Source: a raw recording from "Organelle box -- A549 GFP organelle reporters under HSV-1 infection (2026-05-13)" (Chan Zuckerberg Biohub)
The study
Live A549 human lung adenocarcinoma cells, each well carrying one GFP-tagged organelle marker, were left uninfected or given mCherry-tagged herpes simplex virus 1 (HSV-1) at MOI 3, and imaged every 3 h on a spinning-disk confocal.

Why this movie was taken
It is one field of the uninfected control for the LAMP1 marker, to be compared with infected fields from well B3. Nobody chose it for what it shows, so it may be uneventful. Four panels of one field: top left, GFP-tagged LAMP1 (lysosome marker), maximum projection that may miss part of the cells' depth; top right, label-free phase, one plane; bottom left, the viral mCherry channel, one plane (no virus was added to this well); bottom right, Hoechst (DNA), one plane. Eight frames, at 0, 3, 6, 9, 12, 15, 18 and 21 h after virus was added to the infected wells; 0.352 µm per pixel. Contrast is fixed, gamma 0.7, and bright parts can saturate. Bleaching, drift and focus are uncorrected. Cells can move, divide or detach unseen between frames, and fields of one well may overlap.

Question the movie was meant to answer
Without virus, what do the LAMP1 signal, cell shape, cell number and nuclei do over 21 h, as a baseline for the infected wells?

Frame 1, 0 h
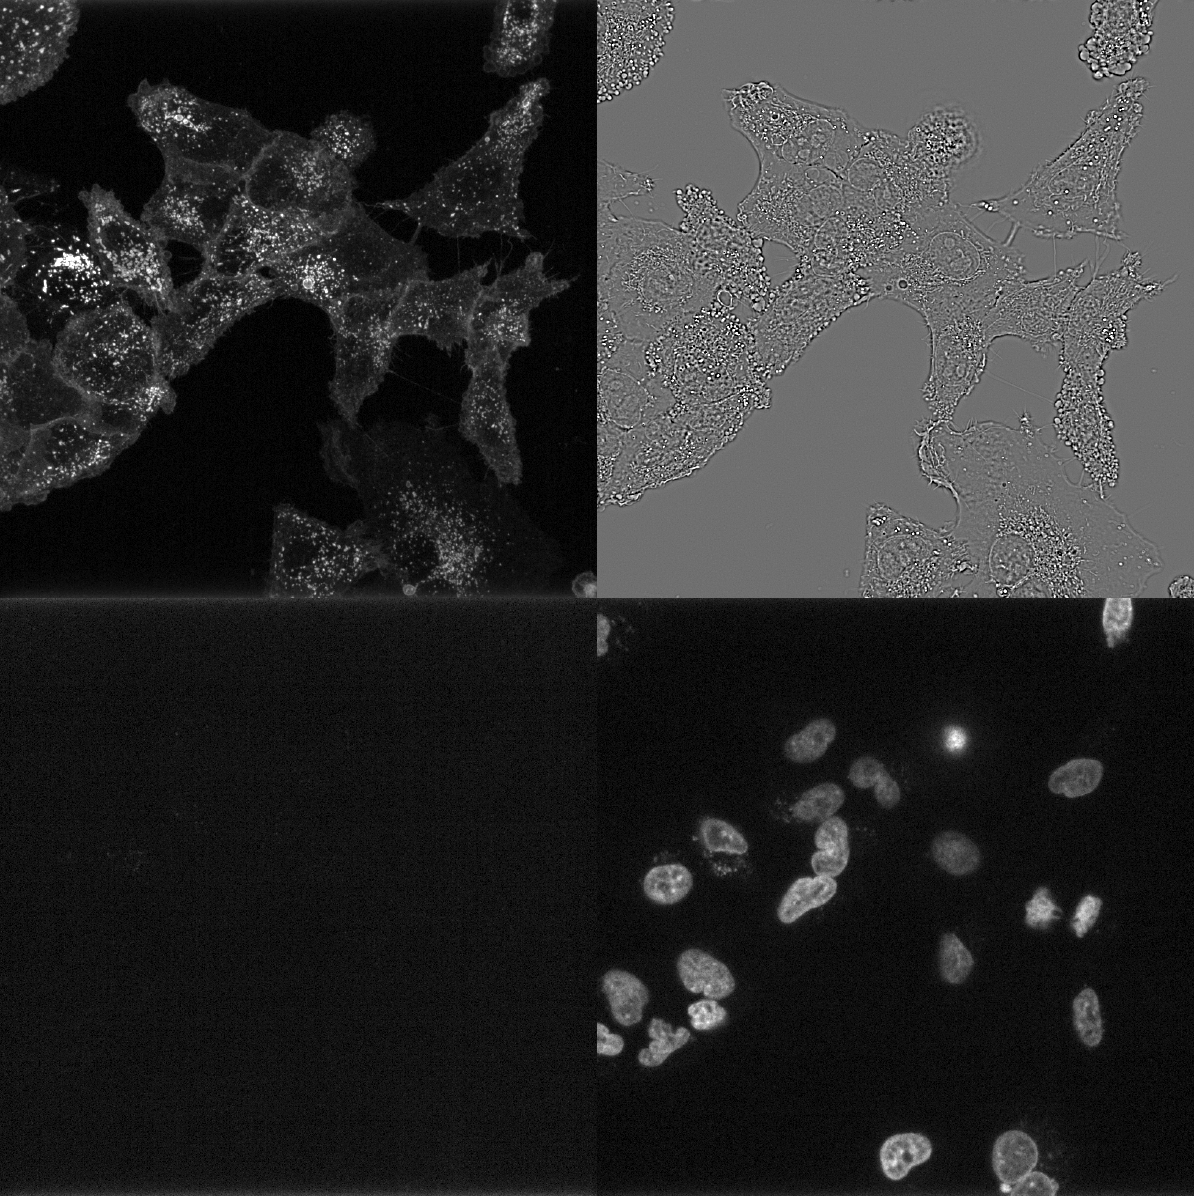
These A549 cells are lung-derived epithelial cancer cells that adhere, migrate and divide. Their lysosomes receive endocytic and autophagic cargo, degrade it with acid hydrolases, and travel along microtubules between the nucleus and the periphery. LAMP1, a heavily glycosylated protein of the lysosomal membrane, also marks late endosomes, and a fraction passes through the plasma membrane. This well shows how lysosomes, cell shape and nuclei behave without HSV-1, which in infected cells is known to remodel nuclei and round cells up.

At 0 h most cells are spread and alive-looking, joined in loose islands that cover only about half the substrate, so they have room to move and proliferate. LAMP1 sits in many separate puncta, often gathered beside the nucleus, while its fainter outlining of cell borders suggests some tagged protein at the surface. In other cells most newly made LAMP1 reaches lysosomes by way of the plasma membrane (PMC13193097); overexpression could add to this, but the tagging method is not stated. Lysosome load varies: one cell on the left holds a far brighter cluster than its neighbours.

About two dozen nuclei are at least partly visible, mostly oval with textured chromatin, though several are lobed, as is common in aneuploid lines. One rounded, raised cell has compact, bright DNA, and could be mitotic or dying. Two small, bright, irregular nuclei of nearly equal Hoechst signal lie side by side on the right, perhaps recent daughters. The viral channel shows no cellular signal above background, as expected.

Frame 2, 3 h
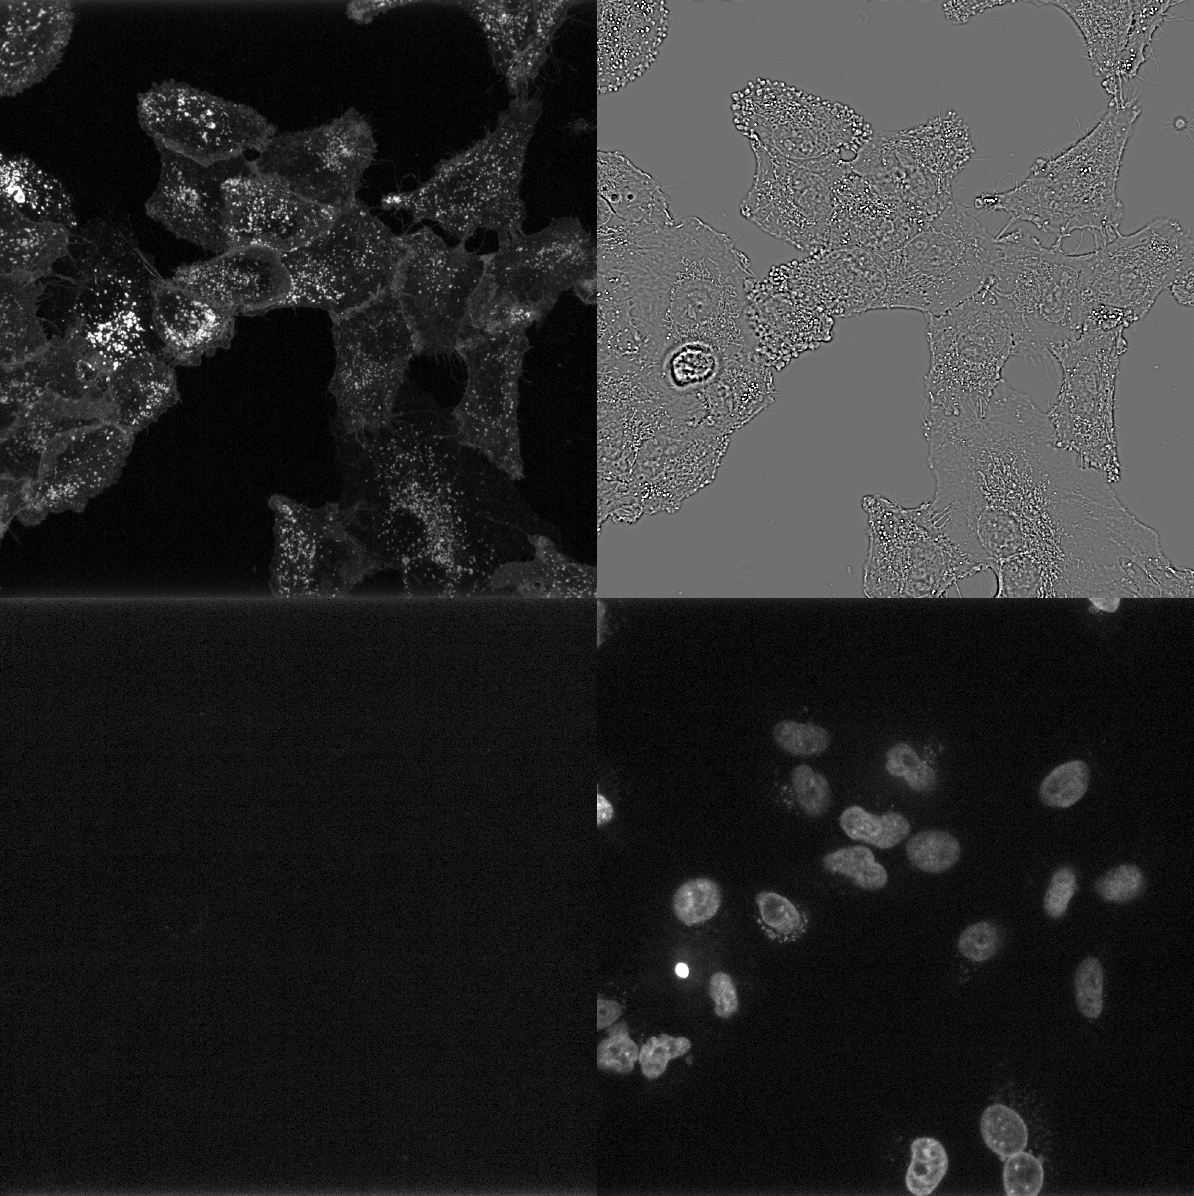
The uninfected cells are spreading and rearranging. Right-hand cells lose much of their beaded margin, flatten, and now contact neighbours and the large lower cell. The two small, bright, irregular nuclei have become smoother, dimmer ovals and moved from about 16 to 21 µm apart, still similar in Hoechst signal. This fits recent daughters decondensing their chromatin after mitosis, although flattening of two contracted cells could look alike.

The rounded cell's compact DNA is gone, with no clear daughter pair. It may have respread or detached while a neighbour moved in. A rounded body with tiny, intensely Hoechst-bright DNA now sits on the left island, probably a dying cell. It lies within about 10 µm of where a beaded, contracted cell had a large nucleus at 0 h, and that nucleus can no longer be found, so the cell probably died there, although a body settling from elsewhere cannot be excluded.

Lysosomes stay punctate. In the LAMP1-bright cell, the cluster has moved to the other side of the nucleus, next to that body; microtubule transport could explain this, but engulfment is unproven. A nearby cell appears to have migrated roughly 30–35 µm, and its perinuclear LAMP1 cluster overlaps cytoplasmic Hoechst dots, perhaps dye trapped in acidic lysosomes.

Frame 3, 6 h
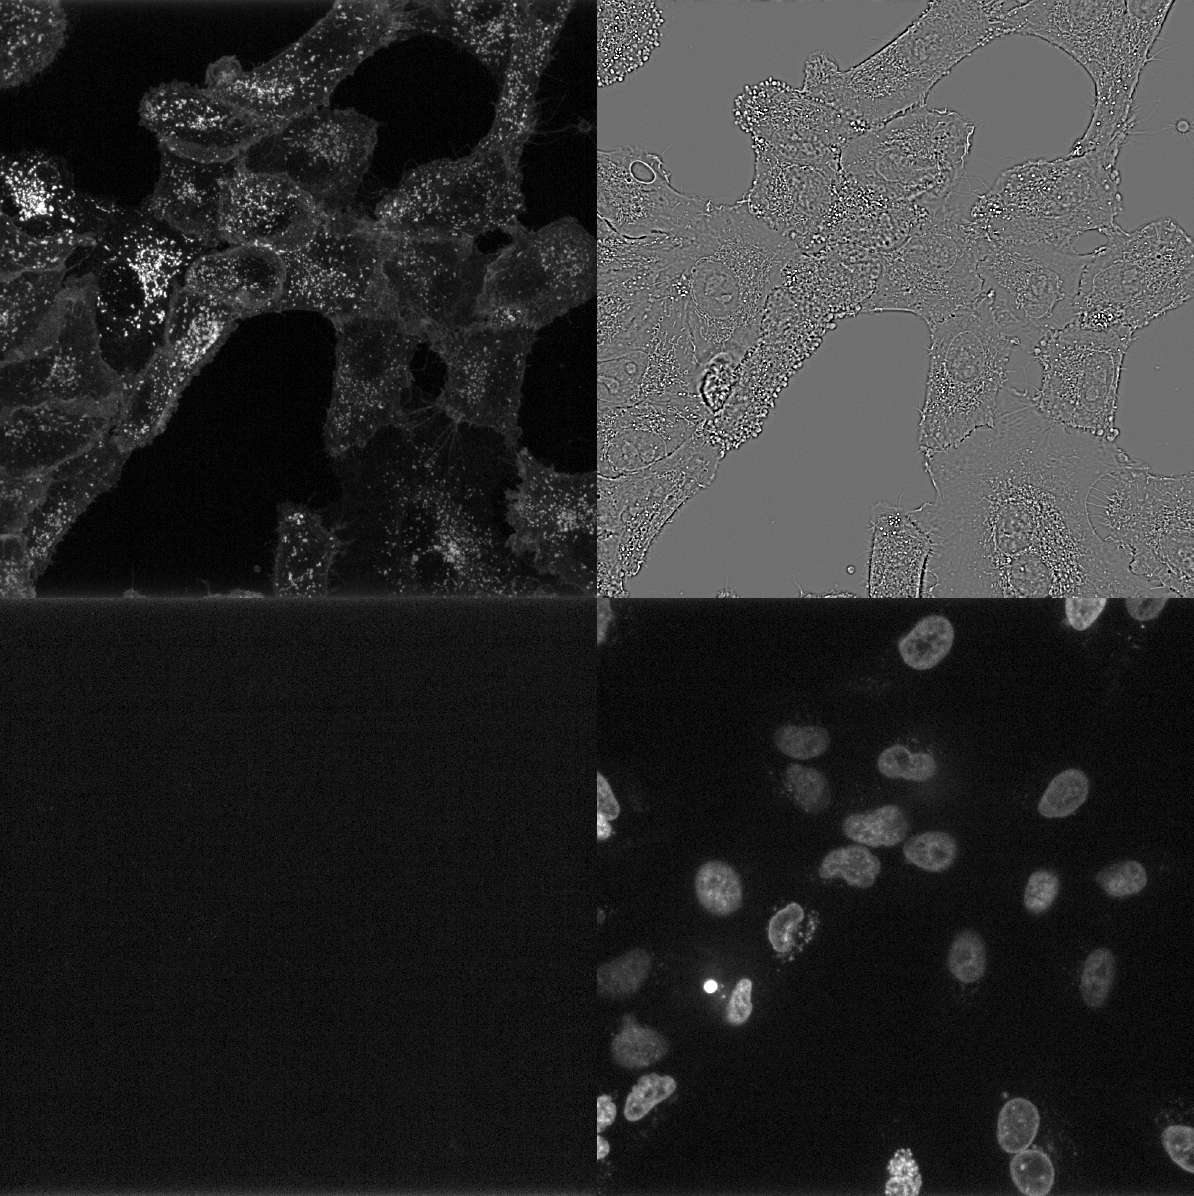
These uninfected cells keep migrating and closing ranks, so the separate islands are merging into a more continuous sheet. A cell from the upper edge has stretched across the gap to reach the central group, and another has entered beside the large lower cell. About five more nuclei are visible than at 3 h, mostly near the field's edges, so immigration explains much of the gain; no division is clearly caught. Two left-island cells have elongated into a strip along the free edge, probably through adhesion and actomyosin tension.

In the LAMP1-bright cell, the lysosomes have shifted away from the dying body, which has itself moved about 10 µm and now lies beside another nucleus. This weakens the idea that this cell was engulfing it. The body's DNA stays compact, consistent with death.

At the bottom edge, a partly visible nucleus has clumped, brighter chromatin. This could be early mitosis or death. Elsewhere LAMP1 remains punctate, and the viral channel stays blank.

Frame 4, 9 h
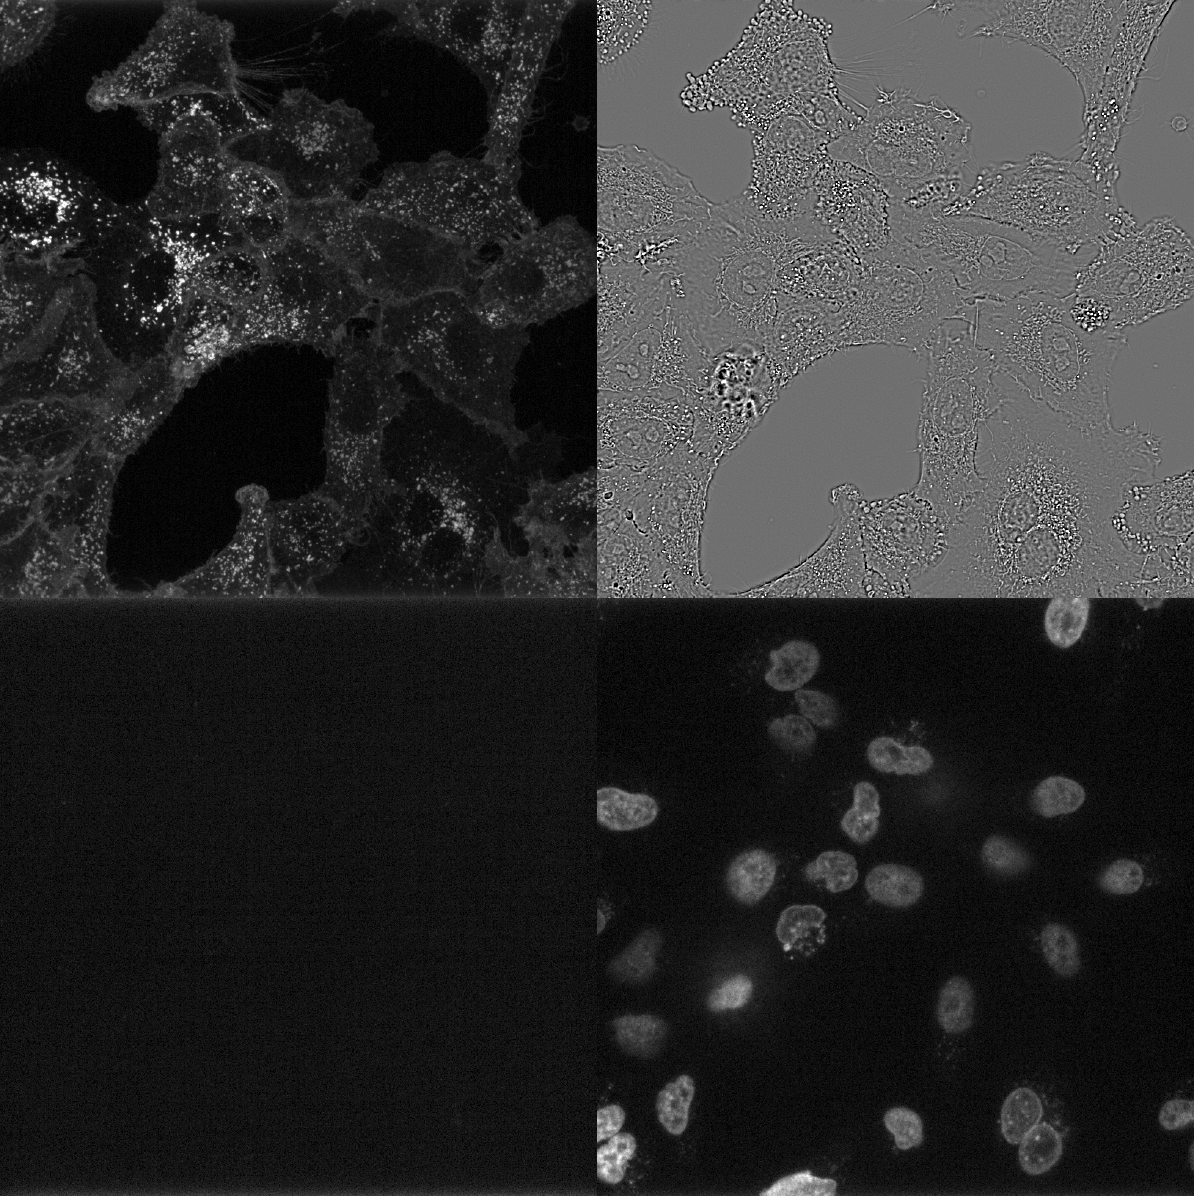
These cells keep crawling, and their contacts prove reversible. The cell that bridged from the upper edge to the central group has let go of its upper neighbour. Its nucleus now lies nearly 50 µm away, about 16 µm per hour, and fine retraction fibres, probably adhesive tethers, trail from its far side. My 6 h picture of steady merging was therefore too simple, although cells entering along the bottom now nearly enclose the lower gap.

The dying body's compact DNA spot is gone, but in phase a larger, vacuolated body remains over a bright, blurred nucleus. The remnant may have lifted out of focus, broken up or been engulfed, or the underlying cell may be rounding up too.

Near the lower edge, the clumped nucleus may have become the smooth oval now beside the large cell, which would argue against death. That oval carries only about half the Hoechst signal the bottom-edge nucleus had at 3 h, so it could be one daughter with its sister out of view, or a different cell that moved in. The large cell's two nuclei have stayed paired, suggesting it is binucleate. Nuclear number barely changes, lysosomes remain punctate, and no viral signal appears.

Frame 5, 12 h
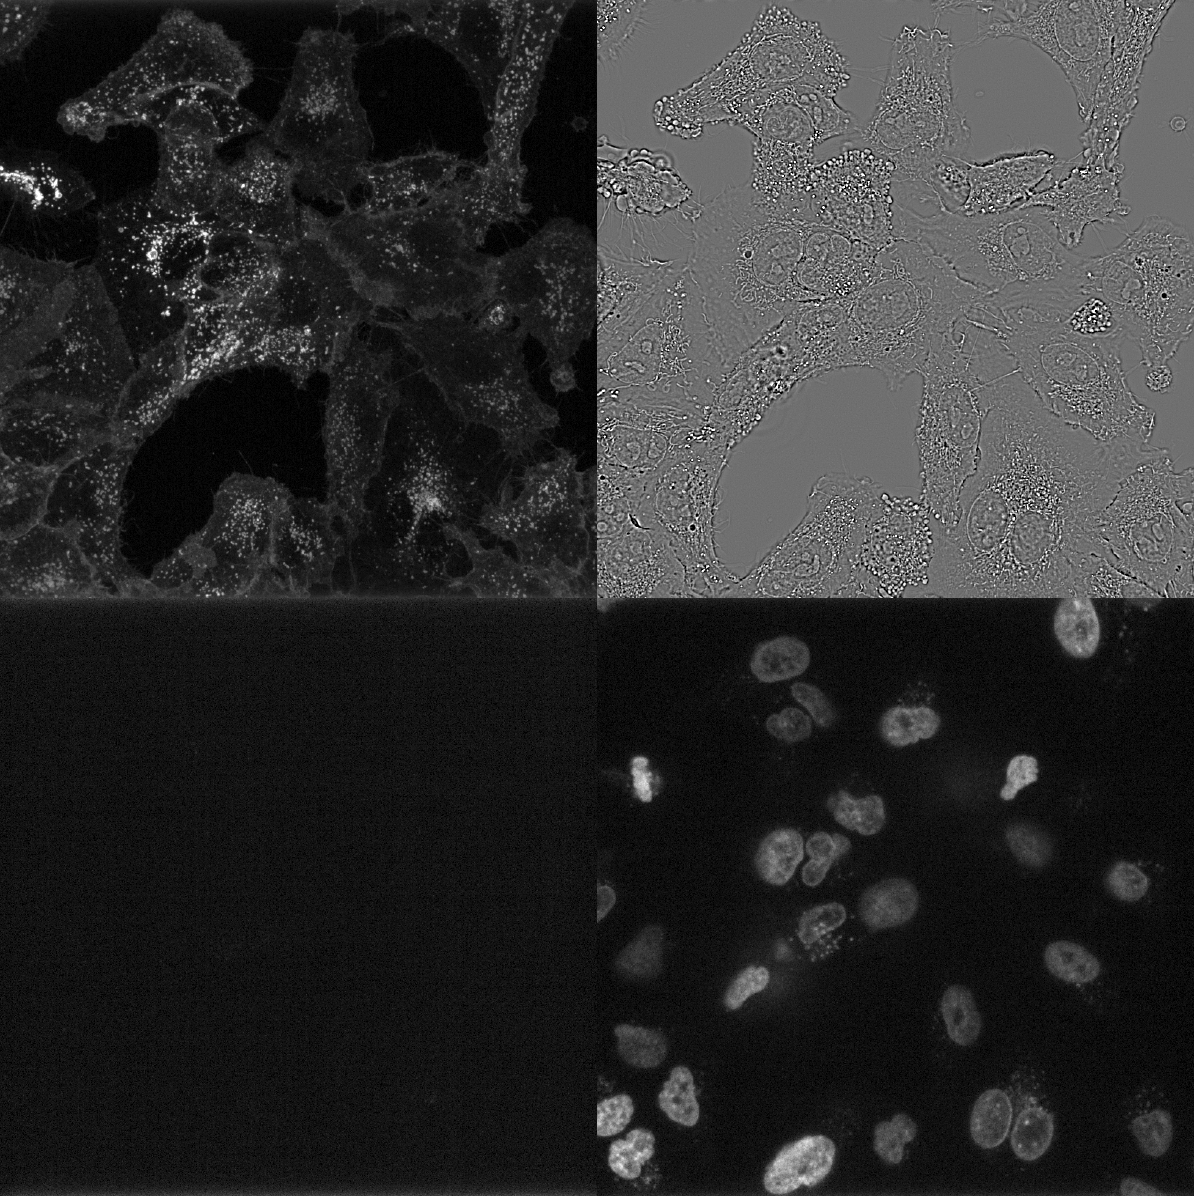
Two uninfected cells have pulled in sharply, one at the left edge and one on the central group's upper right side. Their nuclei have shrunk and brightened as their margins retracted. The left one's DNA is a bar about 16 by 6 µm and the cell is held by radiating retraction fibres, so a mitotic plate seen edge-on is possible, but the beaded, incompletely rounded margin fits retraction or early death as well. The LAMP1 cluster overlapping its DNA does not decide this, because LAMP1 is projected through depth. No division is caught.

The vacuolated body has dwindled to a patch of round inclusions, and the cell beneath remains spread with a compact, elongated nucleus, so my earlier suggestion that it might be rounding up looks wrong. A faint Hoechst spot lies nearby, compatible with an engulfed remnant, though most of the body may have detached.

Lysosomes redistribute, and the LAMP1 signal per area of cell has drifted down by about a fifth since 0 h, which bleaching, thinner cells or focus could explain as well as fewer lysosomes. In the LAMP1-bright cell, the one-sided cluster now encircles the nucleus. In the probably binucleate cell, lysosomes converge between the nuclei, probably by dynein transport toward a shared microtubule-organizing centre. Cells advancing from below shrink the lower gap. The viral channel stays blank.

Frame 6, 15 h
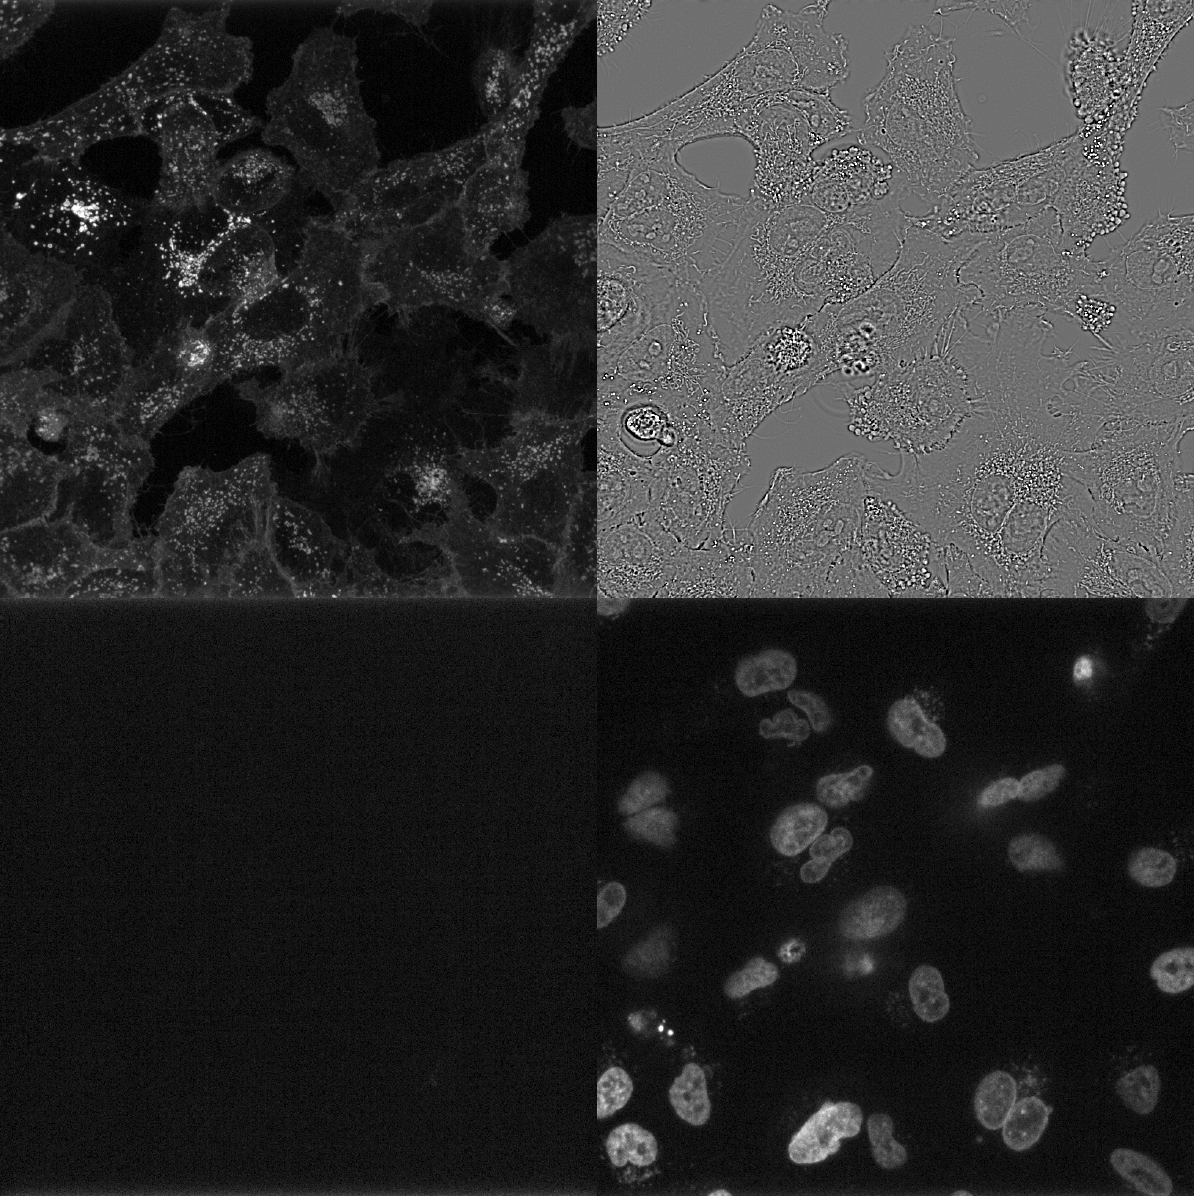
Uninfected A549 cells are both recovering from retraction and dying. The two cells that pulled in by 12 h have respread, so early death now looks wrong for either. The left-edge cell, with its bright LAMP1 cluster, holds two adjacent nuclei with almost identical Hoechst signal. Equal halves fit daughters of the bar-like DNA. The nuclei share one lysosome cluster and no division plane is seen, so cytokinesis may have failed, or the cell may already have been binucleate and was compressed. The other's nucleus is now two touching lobes or nuclei, equally ambiguous.

Elsewhere, several rounded bodies have appeared. One on the left contains tiny, intense DNA spots, where a dim nucleus has gone, so it is probably apoptotic. Two lie on the central strip, where the nucleus with Hoechst dots is no longer recognizable. One has a shrunken, granular DNA mass within concentrated LAMP1, so death or an engulfed corpse is possible. A top-right cell has rounded around compact DNA, either mitotic or dying.

The neighbouring cell spreads into the lower gap, its nucleus shifting about 14 µm. On its other side another cell has left its place above the large binucleate cell, which now occupies that space. The viral channel stays blank, so this turnover belongs to the baseline.

